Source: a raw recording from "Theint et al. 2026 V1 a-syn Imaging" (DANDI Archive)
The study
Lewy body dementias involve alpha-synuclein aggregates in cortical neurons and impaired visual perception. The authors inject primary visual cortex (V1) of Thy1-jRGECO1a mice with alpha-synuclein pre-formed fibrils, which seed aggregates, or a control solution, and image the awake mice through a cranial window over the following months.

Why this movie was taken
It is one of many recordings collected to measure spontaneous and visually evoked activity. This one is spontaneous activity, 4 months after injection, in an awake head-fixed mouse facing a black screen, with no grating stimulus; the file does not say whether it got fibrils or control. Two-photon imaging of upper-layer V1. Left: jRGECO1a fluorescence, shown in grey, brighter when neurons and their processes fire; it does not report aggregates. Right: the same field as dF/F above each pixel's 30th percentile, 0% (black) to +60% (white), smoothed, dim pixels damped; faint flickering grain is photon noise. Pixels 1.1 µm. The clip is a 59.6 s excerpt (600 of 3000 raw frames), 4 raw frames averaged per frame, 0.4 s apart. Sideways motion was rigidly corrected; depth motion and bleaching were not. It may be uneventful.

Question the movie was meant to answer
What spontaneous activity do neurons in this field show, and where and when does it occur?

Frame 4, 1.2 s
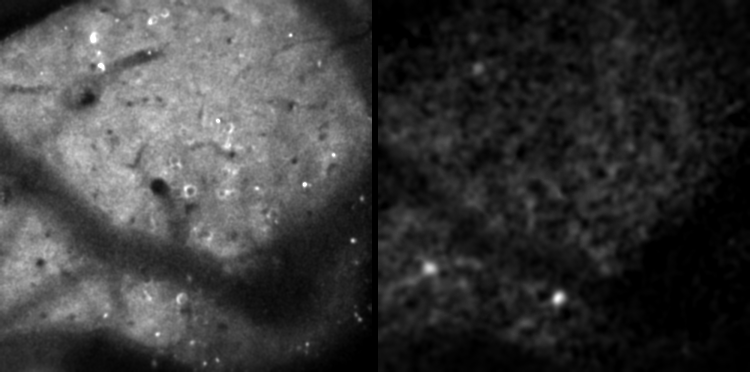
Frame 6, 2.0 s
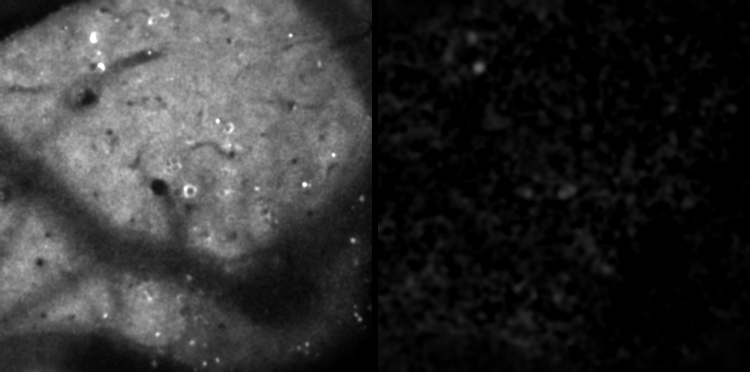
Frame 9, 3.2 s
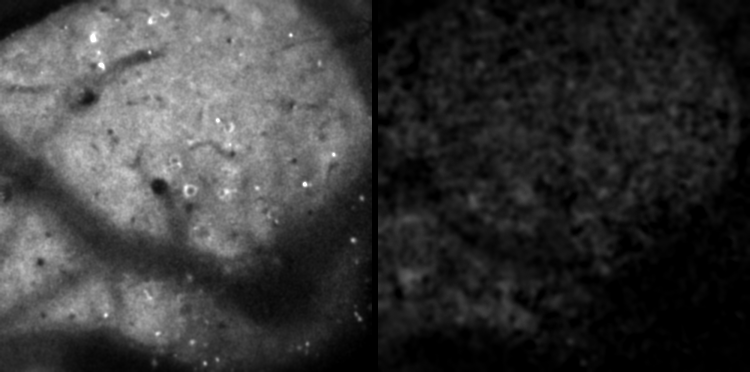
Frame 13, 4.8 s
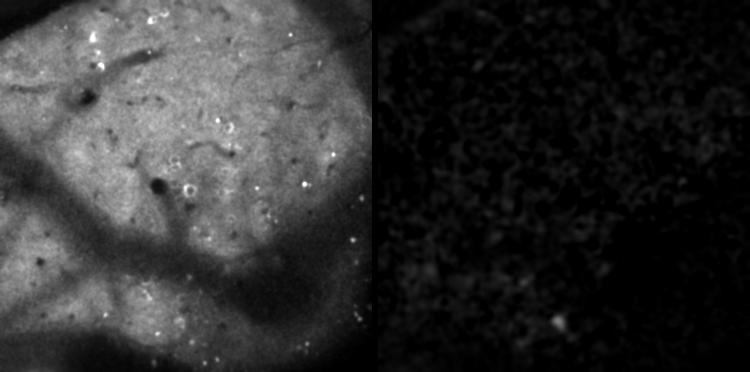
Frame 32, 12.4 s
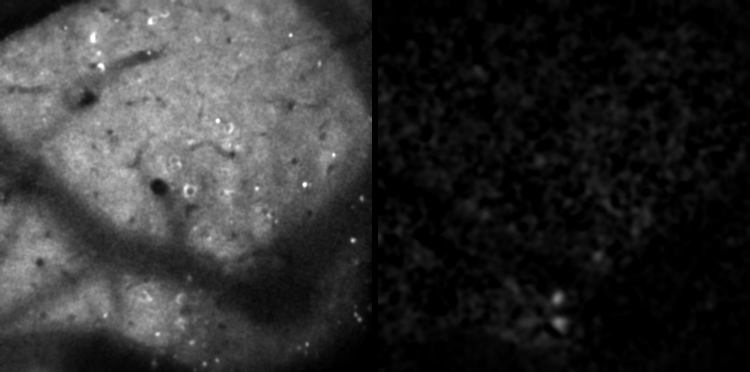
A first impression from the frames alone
One neuron follows regional neuropil rises, another fires when the neuropil is dark. Seen: the neuron beside the small round vessel is raised in many frames with regional brightening on its side (1.2, 13.6, 18.0 to 18.4, 56.4, weakly 59.6 s). The ringed cell is clearest when its surroundings are dim or nearly dark (10.0, 22.0 to 23.6, 54.4 s). The notes treat these as separate events and do not compare the two coupling patterns. Known: cortical neurons differ widely in how strongly they follow population activity. Inference: the field may contain a population-coupled and a population-independent cell. Against this, neuropil leaks into the somatic signal, the first cell borders a vessel, and it shows no clear transient at the 3.2 and 41.2 s rises.

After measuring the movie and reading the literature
Two neurons differ in following surrounding brain activity
In this one-minute recording, seven of one brain cell's eight flashes came when the tissue was brighter than usual while another cell's seven flashes came at unrelated times, a kind of variation among cells already known and too weakly sampled here to be called a lasting trait.

In visual cortex at rest, a neuron may fire with the surrounding network or apart from it. The reader saw one cell of each sort: cell A, beside a small round vessel, and cell B, a bright ring near a penetrating vessel.

The proper test, all 3000 raw frames and the same cells in another session, could not be run; the other movies of this mouse show different fields. Whether coupling is a lasting trait of either cell is untested.

What is seen: both cells fire, with rises up to 67% and 33.5%, mostly well above the local neuropil. Seven of A's eight transients fall at or above the 72nd percentile of field neuropil. B's seven split three below and four above the median, which is chance. So "fires when the neuropil is dark" is wrong for B; it is indifferent. A is not a strict follower either: it fires at 28.0 s with average neuropil, is weak at 3.2 and 41.2 s, and lags its surround at the largest regional rise, 17.6 s.

How firm is the contrast? After 0.7 neuropil subtraction A correlates at 0.51 with distant neuropil and B at 0.08. The gap of 0.43 shrinks to 0.18, then 0.11, as peak frames are dropped, with intervals including zero. Plain neuropil reaches 0.50, so A's correlation alone proves little, and full regression on its surround leaves nothing. A's timing is better evidence: P 0.007, and none of 300 surrogates with random timing plus leak matched it. Yet at coefficient 1.3 or more, without its two largest events, it is not significant, and no value survives correction for 38 active spots. A is not unusual: 5 of 19 spots with enough events score as high.

Could processing have made this? Traces come from the fluorescence panel, not the dF/F display. Averaging four frames to 0.4 s hides order within a rise, and a 60 s excerpt with one or two large population events can set the ranking. Image shift, focus and laser gain are unlikely sources; leak from above and below the plane is a real one.

Biologically the contrast is expected. Population coupling has been plotted for 15,281 neurons in awake mouse visual cortex (PMC7224697), and V1 neuropil is known to be coherent over 200 µm and to leak into somata (PMC5519560). Only another example pair is left as new. The source preprint could not be read and the mouse's treatment is unknown, so no link to alpha-synuclein can be drawn.

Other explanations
1. Neuropil leak mainly sets the difference (about 28%). For: plain neuropil discs score 0.34 (5-95%: 0.10-0.50) after 0.7 subtraction, so A's 0.51 is only just above and B's 0.08 just below; full regression on A's annulus (slope 1.98) leaves -0.03; A falls to 0.18 at coefficient 1.6, and to 0.18 at coefficient 1 without four peak frames; its timing fades under heavy subtraction. Against: A's transients are localised and mostly two or more times the annulus rise; the surrogate test.

2. Chance from few events and selection by eye (about 14%). For: bootstrap intervals include zero without peak frames; P 0.12 with three events left at coefficient 1.3. Against: the 0.7 timing test survives without the two largest events, uncorrected for selection.

3. Focus, motion, vessel or laser artefact (about 3%). For: whole-image match dips at 17.6 and 56.4 s, local structure match is lowest of all at 56.4 s (0.931), and the vessel beside A brightens 15.4% then. Against: largest shift 0.45 px, structure match elsewhere only slightly higher (median 0.946), one fixed punctum changes 4% (others vary more: +22.6, +10.3, -6.8%), off-tissue 2.3%, and structure match barely relates to A (r = -0.14).

4. An alpha-synuclein effect: cannot be tested; treatment and aggregates are unknown.

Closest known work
Nearest opened: PMC7224697 (eLife 2020, passages). Population coupling from two-photon dF/F in awake mouse visual cortex, 15,281 neurons in 64 experiments, shown as a distribution. Same area and measure; differs in that mice viewed stimuli, the reference was mean neuronal activity, and neuropil was removed. What is left as new here: only one more pair of example cells, in spontaneous activity.

PMC5519560 (2017, passages opened): V1 neuropil is coherent to at least 200 µm and contaminates somata with a typical scale of 0.6. Explains the shared background; studies visual responses.

PMC4449271 (Okun et al. 2015): not opened, unavailable. Cited by both papers above for diverse population coupling in sensory cortex.

PMC13171287: abstract only. Strong and weak couplers as extremes of a continuous spectrum in macaque V1/V4.

PMC6450901: abstract only. High and low coupling coexist in rat motor cortex.

PMC8643497: passages opened. Striatal fibril seeding raised pairwise correlations during whisking but not at rest in mouse somatosensory cortex; no single-cell population coupling in the passages read.

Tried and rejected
B as an inverse, neuropil-avoiding cell: rejected. Pure focus, motion or gain artefact: judged unlikely. Two discrete classes: not supported, 38 active ROIs form a spread; some of these peak with the neuropil and may not be somata. Leak alone creating A's timing: not reproduced in 300 surrogates. Following the cells into other sessions: different fields. Full annulus regression is over-aggressive and was read only as a bound. The 8-bit, 600-frame clip cannot replace the 3000 raw frames the reader asked for.

